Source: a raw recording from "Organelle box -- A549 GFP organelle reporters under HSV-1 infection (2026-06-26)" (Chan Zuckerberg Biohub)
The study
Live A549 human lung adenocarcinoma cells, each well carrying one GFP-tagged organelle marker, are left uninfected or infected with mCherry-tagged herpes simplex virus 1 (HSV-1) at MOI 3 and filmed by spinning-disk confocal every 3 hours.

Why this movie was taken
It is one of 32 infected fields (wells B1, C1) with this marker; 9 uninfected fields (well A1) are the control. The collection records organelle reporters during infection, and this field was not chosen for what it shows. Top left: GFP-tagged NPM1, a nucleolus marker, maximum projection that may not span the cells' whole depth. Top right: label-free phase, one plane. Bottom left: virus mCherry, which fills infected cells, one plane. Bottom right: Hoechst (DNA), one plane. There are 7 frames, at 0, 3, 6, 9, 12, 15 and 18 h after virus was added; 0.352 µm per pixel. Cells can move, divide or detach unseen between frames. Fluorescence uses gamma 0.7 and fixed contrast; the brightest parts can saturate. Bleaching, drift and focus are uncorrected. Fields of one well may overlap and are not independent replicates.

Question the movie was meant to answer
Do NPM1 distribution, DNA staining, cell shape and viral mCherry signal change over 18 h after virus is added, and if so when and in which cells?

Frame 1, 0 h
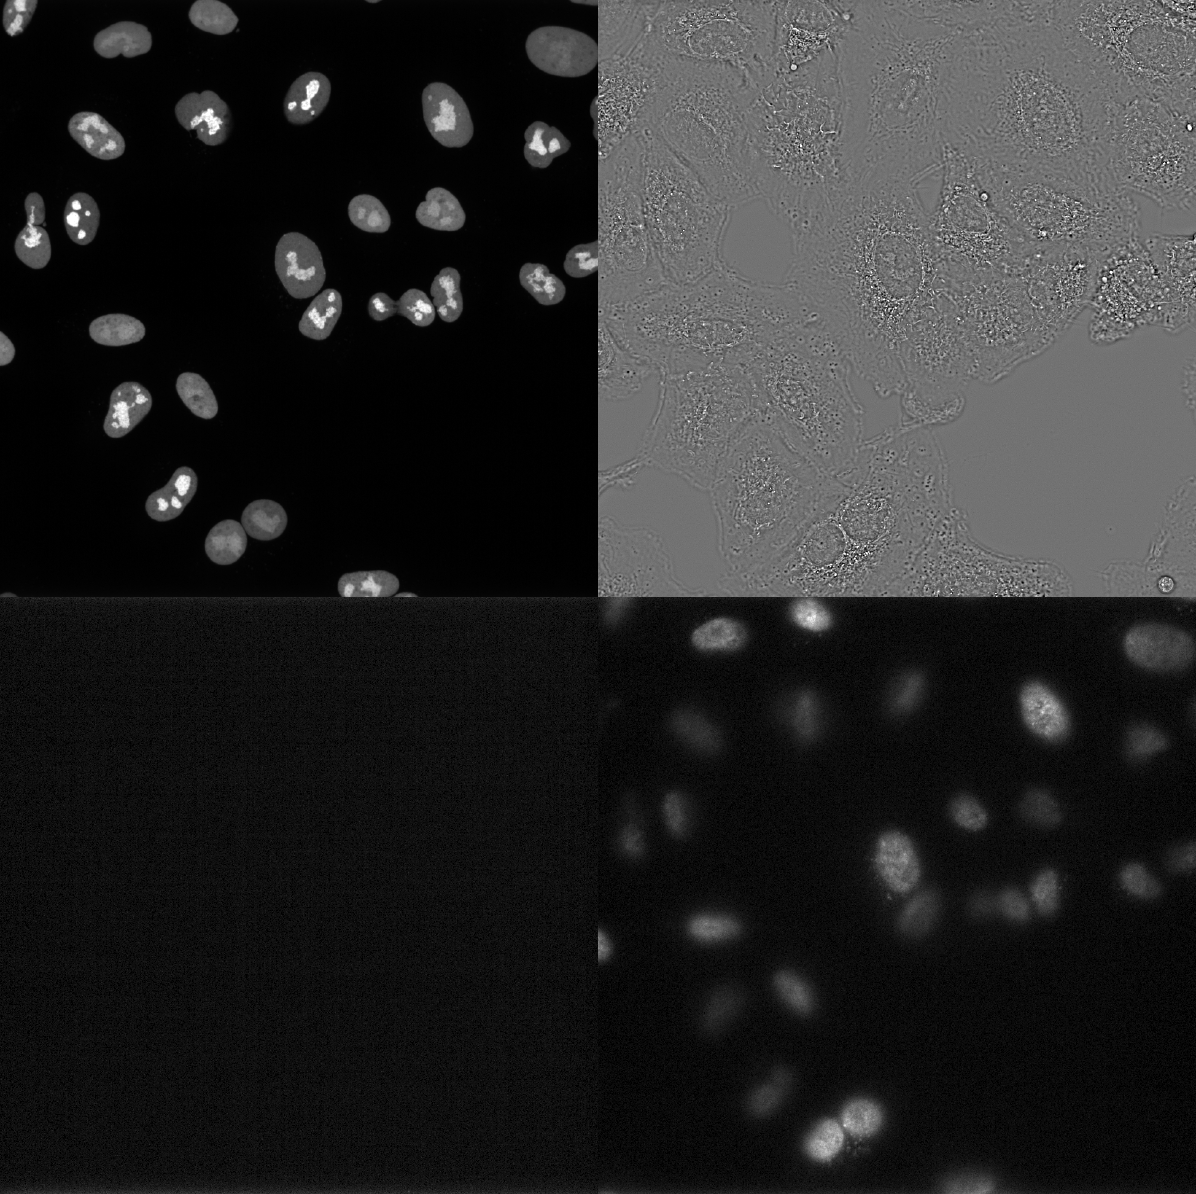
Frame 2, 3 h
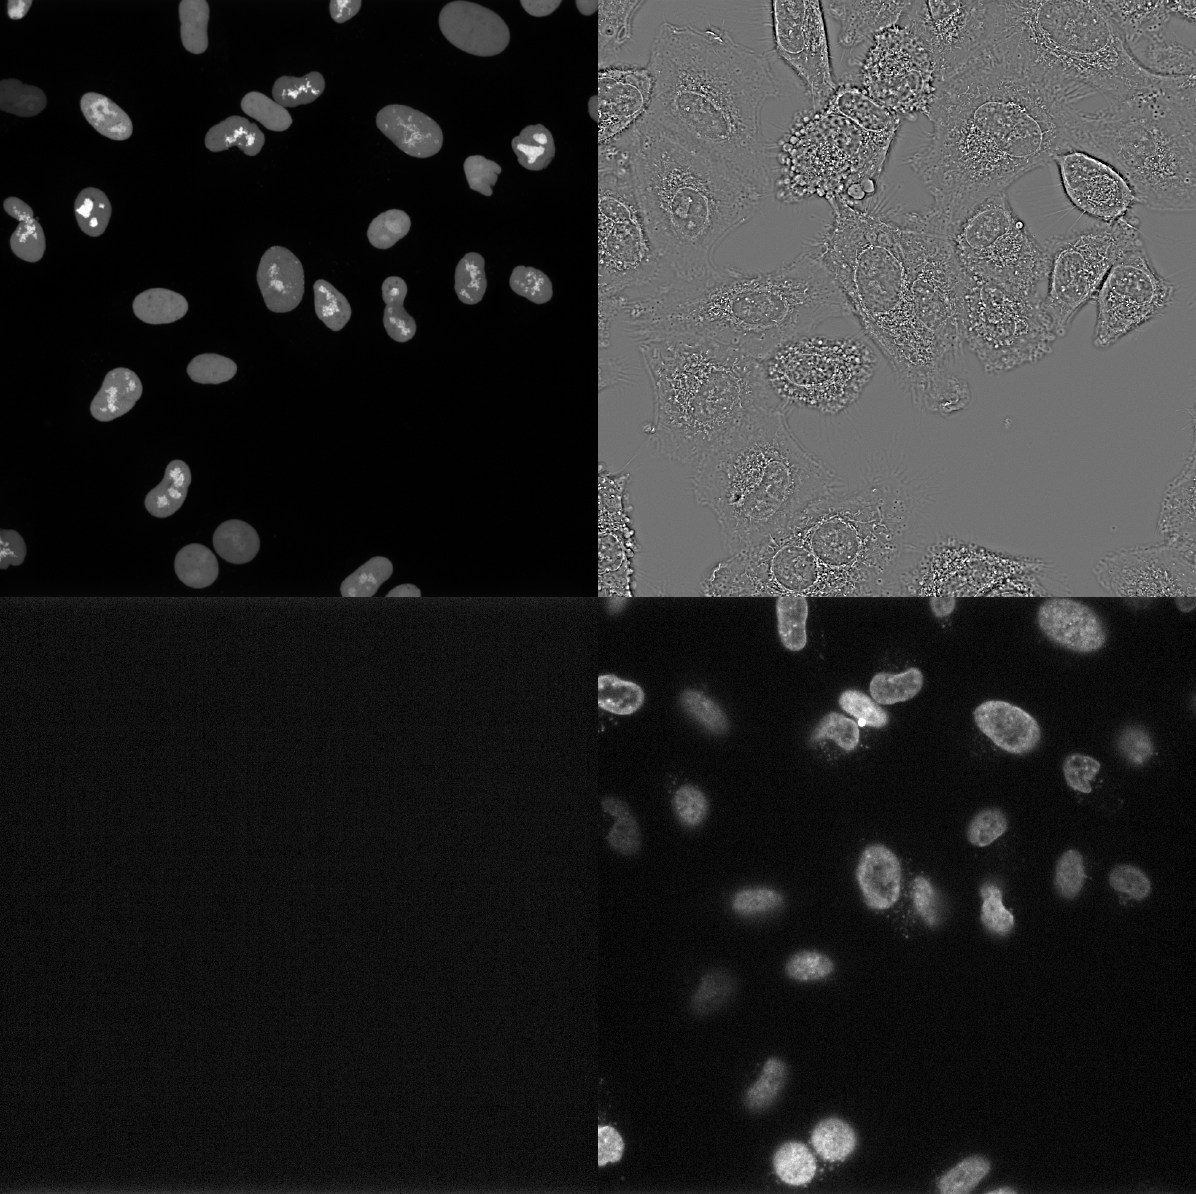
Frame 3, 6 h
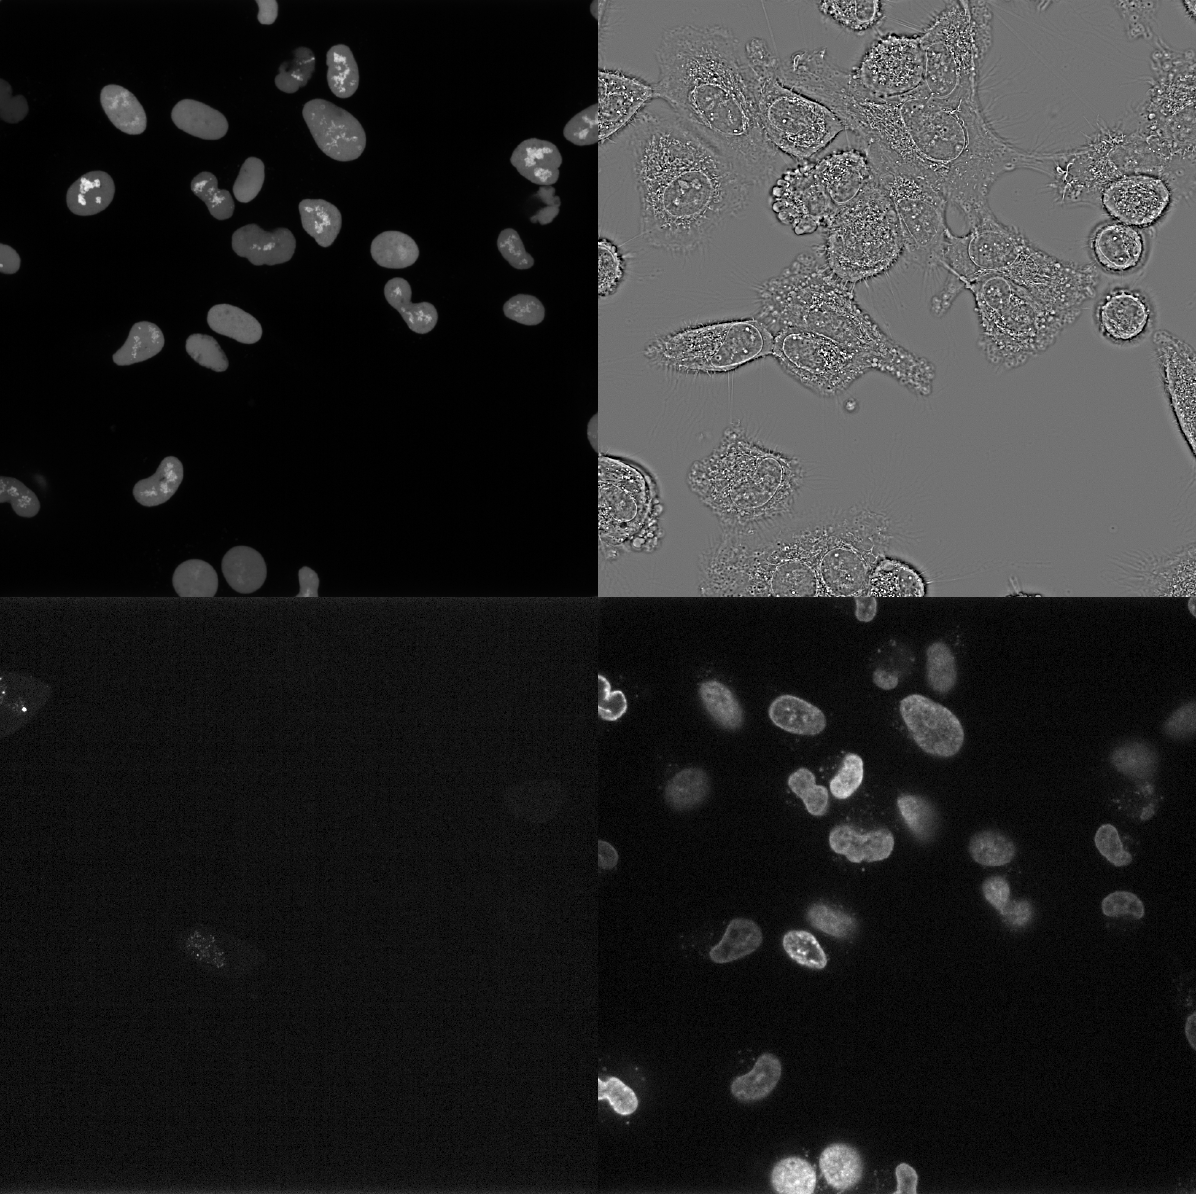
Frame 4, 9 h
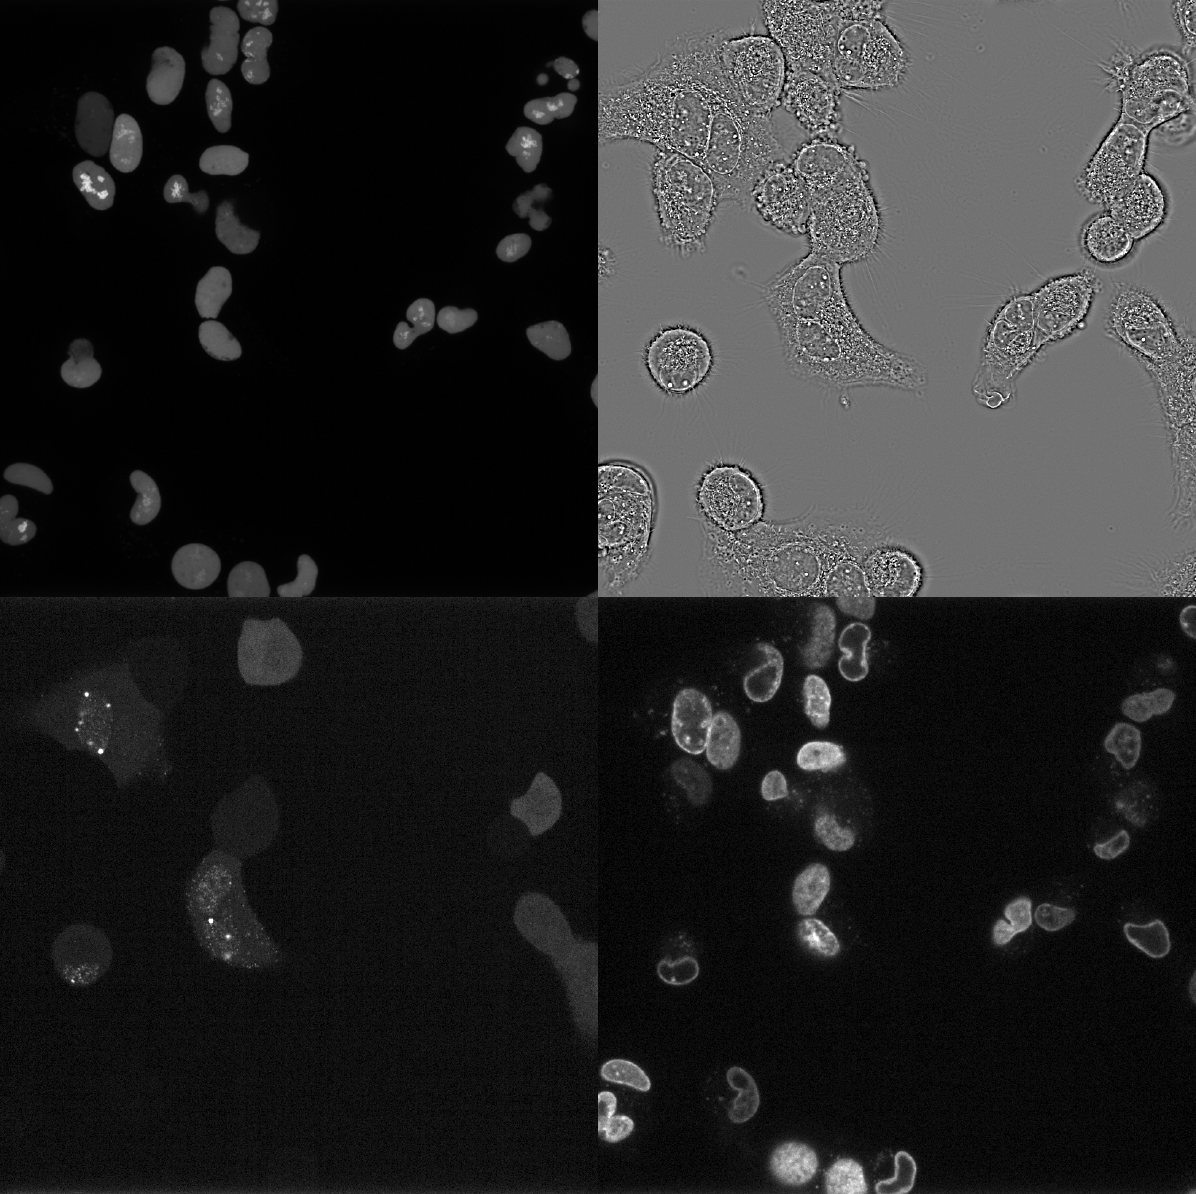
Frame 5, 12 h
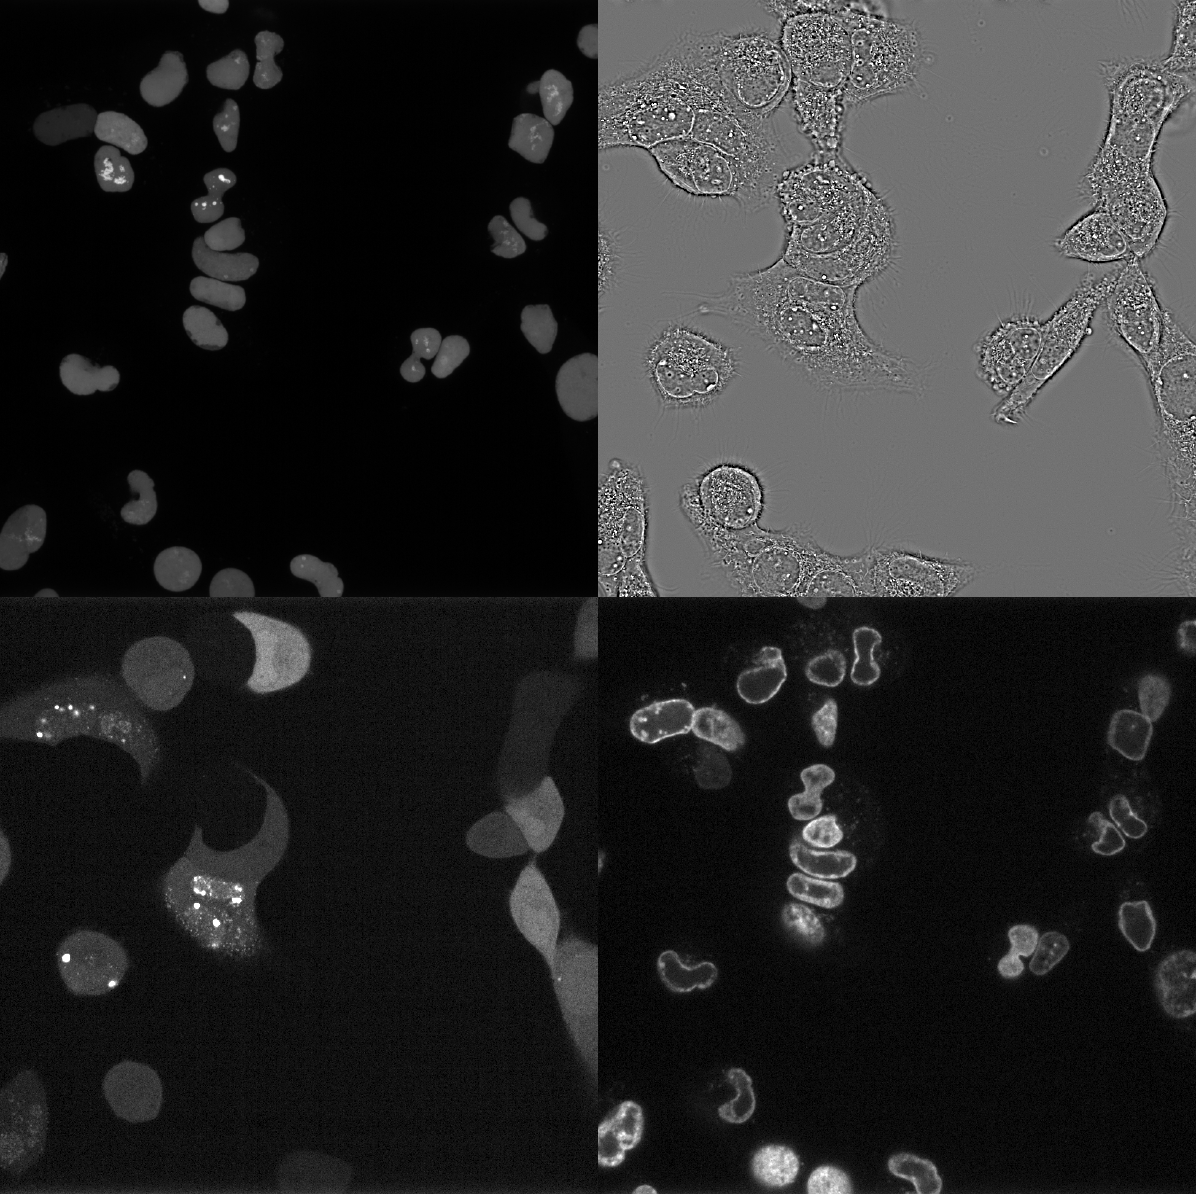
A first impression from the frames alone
Nucleoli break up across most of the field before any viral reporter, so too broadly for the few cells that express first. In the frames, broad lobed nucleoli at 0 h become thin beaded clusters by 3 h in many cells with no detectable mCherry, and many cells contract. Only two or three cells are positive by 6 h, and some nuclei stay compact. The notes report that two uninfected fields keep compact nucleoli. Established: at MOI 3 most cells should receive virus, and nucleolar proteins redistribute in HSV-1 infection. Inference: incoming tegument proteins, immediate-early products, receptor signalling or a soluble component of the inoculum could act before the reporter. The wells differ in inoculum as well as infection.

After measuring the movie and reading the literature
Nucleoli start eroding hours before the viral reporter
Within three hours of adding herpes virus, the nucleolar protein NPM1 fades from nucleoli in about half of the tracked cells (36 of 71, against 0 of 61 uninfected), before any red viral marker is seen; most cells turn red later, so early infection with a late marker is the simplest, though untested, reading.

First, what could not be tested. Nothing here marks early viral proteins at 3 h, no well received mock or inactivated inoculum, and the single cell-by-cell test available at 3 h was null: depth of nucleolar loss does not predict later mCherry. Cause and mechanism are therefore inference.

What is seen. NPM1 marks the granular part of the nucleolus, where ribosomes are assembled. At 0 h it forms broad bright lobes; at 3 h these are thinner and beaded in many nuclei. Tracking the same nuclei, contrast falls by more than a fifth in 36 of 71 infected nuclei in three fields of two wells, 13 of 20 in this field, and in 0 of 61 uninfected nuclei in three fields of one well. Projection, focus, bleaching and saturation are unlikely causes: the same projection shows no fall in controls, GFP edges stay sharp, controls dim about 5%, and saturation hides the effect. A projection missing part of single nuclei cannot be excluded. Pieces do not multiply and nucleoplasmic signal does not clearly rise, so this is erosion, with destination unknown. Contraction at 3 h is slight or absent by the phase measure. Infected nuclei were already somewhat lower at 0 h.

None of 92 infected nuclei is mCherry-positive at 3 h, and 10 of 102 are at 6 h; 82 of 86 are by 18 h. So the reader was right that the change precedes the reporter, but 'too broad for the few that express first' does not follow, because nearly all express later. In 22 of 23 tracked nuclei showing both events the NPM1 fall came first; for 14 of them it was present at 3 h, when no control crosses the cut-off. By 6 h over a tenth of controls do, so the rest are weaker. One nucleus stayed compact to 6 h beside affected neighbours and collapsed as mCherry rose, as asynchronous infection predicts.

Early infection with a late reporter is the best reading, about 65%. ICP22 inhibition of CDK9 is a candidate, untested. Against it stand the null 3 h correlation and a handful of depleted nuclei still negative at 12-18 h (5, 3 and 2). Abortive infection, virion proteins, an inoculum factor or a well difference remain possible.

HSV-1 dispersal of NPM1 is known, with UL24 involved. The nearest paper opened describes B23 as little affected until 8-14 h in fixed HeLa cells. The live within-cell fall by 3 h is what is left as new, and may partly reflect sensitivity, cell line or tag. No paper comes with the data.

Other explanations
(a) Virion proteins or receptor signalling without productive infection, including abortive infection: about 15%. For: tracked nuclei still mCherry-negative at 12 h (n=5), 15 h (n=3), 18 h (n=2) have contrast ratios near 0.5-0.6; the 3 h loss does not scale with later reporter. Against: tiny numbers, single-plane reporter, large delay between cells.
(b) Soluble inoculum component, or medium, handling or well difference: about 15%. For: one control well with no stated mock inoculum; infected fields share one stock; 0 h contrast already lower; the null 3 h correlation. Against: some cells unaffected to 6 h beside affected ones; the change progresses. Not excluded.
(c) Imaging: about 3%. Bleaching (~5% per 3 h in controls), GFP sharpness (0.309→0.320) and saturation (hides the fall) argue against. A maximum projection that misses part of the nucleus could lower contrast in single cells; the same projection shows no fall in 61 control nuclei. Hoechst focus differs between 0 and 3 h and was not used.
(d) Secondary to contraction: about 2%. NPM1 falls in B1_6 and C1_4 with phase area unchanged at 3 h.

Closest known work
Nearest: PMC2885023 (opened, passages): HSV-1 MOI 5, fixed HeLa; B23.1/NPM1 said to be not markedly affected until after 8-14 h, still marking nucleoli at 7 h, no longer in discrete centres by 24 h; cites Calle 2008 for spread through the nucleus by 14 h. Same protein and end state. What is left as new: a fall within the same living cells by 3 h, ahead of the reporter; cell line, GFP tag and quantitative readout differ, so the earlier time may reflect sensitivity. PMC3019417 (opened in full): HSV-1 redistributes B23, UL24 involved and sufficient; no time course there. PMC10535440 (opened, passages): restates UL24's effect on nucleolin and B23; infected imaging at 9 and 18 h. Lymberopoulos 2011 (primary B23/UL24 paper): seen only as a citation. PMC10723795 (opened, passages): CDK9-inhibiting drugs disperse nucleolin in 2-3 h; no virus. PMC4169428 (opened, no passage matched; abstract): ICP22 binds CDK9. PMC5671993 (opened, passages): live mCherry HSV-1, onset varies by more than 3 h between cells; no nucleolar readout. PMC5722503: not opened, abstract excerpt.

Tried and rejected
Piece counting: did not rise (1.9→1.8). First mCherry threshold (20th-percentile background) overcounted positives; redone with the background mode and 0.005 above it, just over the 99.7th percentile of controls (0.0048). 3 h loss as predictor of reporter: null in both versions (excess ratio, rho -0.29, p=0.13 at 9 h and p=0.19 at 12 h; B1_6 alone rho -0.90, n=5; a check: contrast ratio as above). Positive vs negative contrast at one time (1.29 vs 2.28 at 6 h) is confounded by cells with low NPM1 contrast from the start, so tracked ratios were used. Tracks were checked by eye in galleries, but only 27 reach 9 h and these may not represent cells lost or detached. Overlapping cells can lend mCherry to a nucleus. One literature search was refused at the limit.

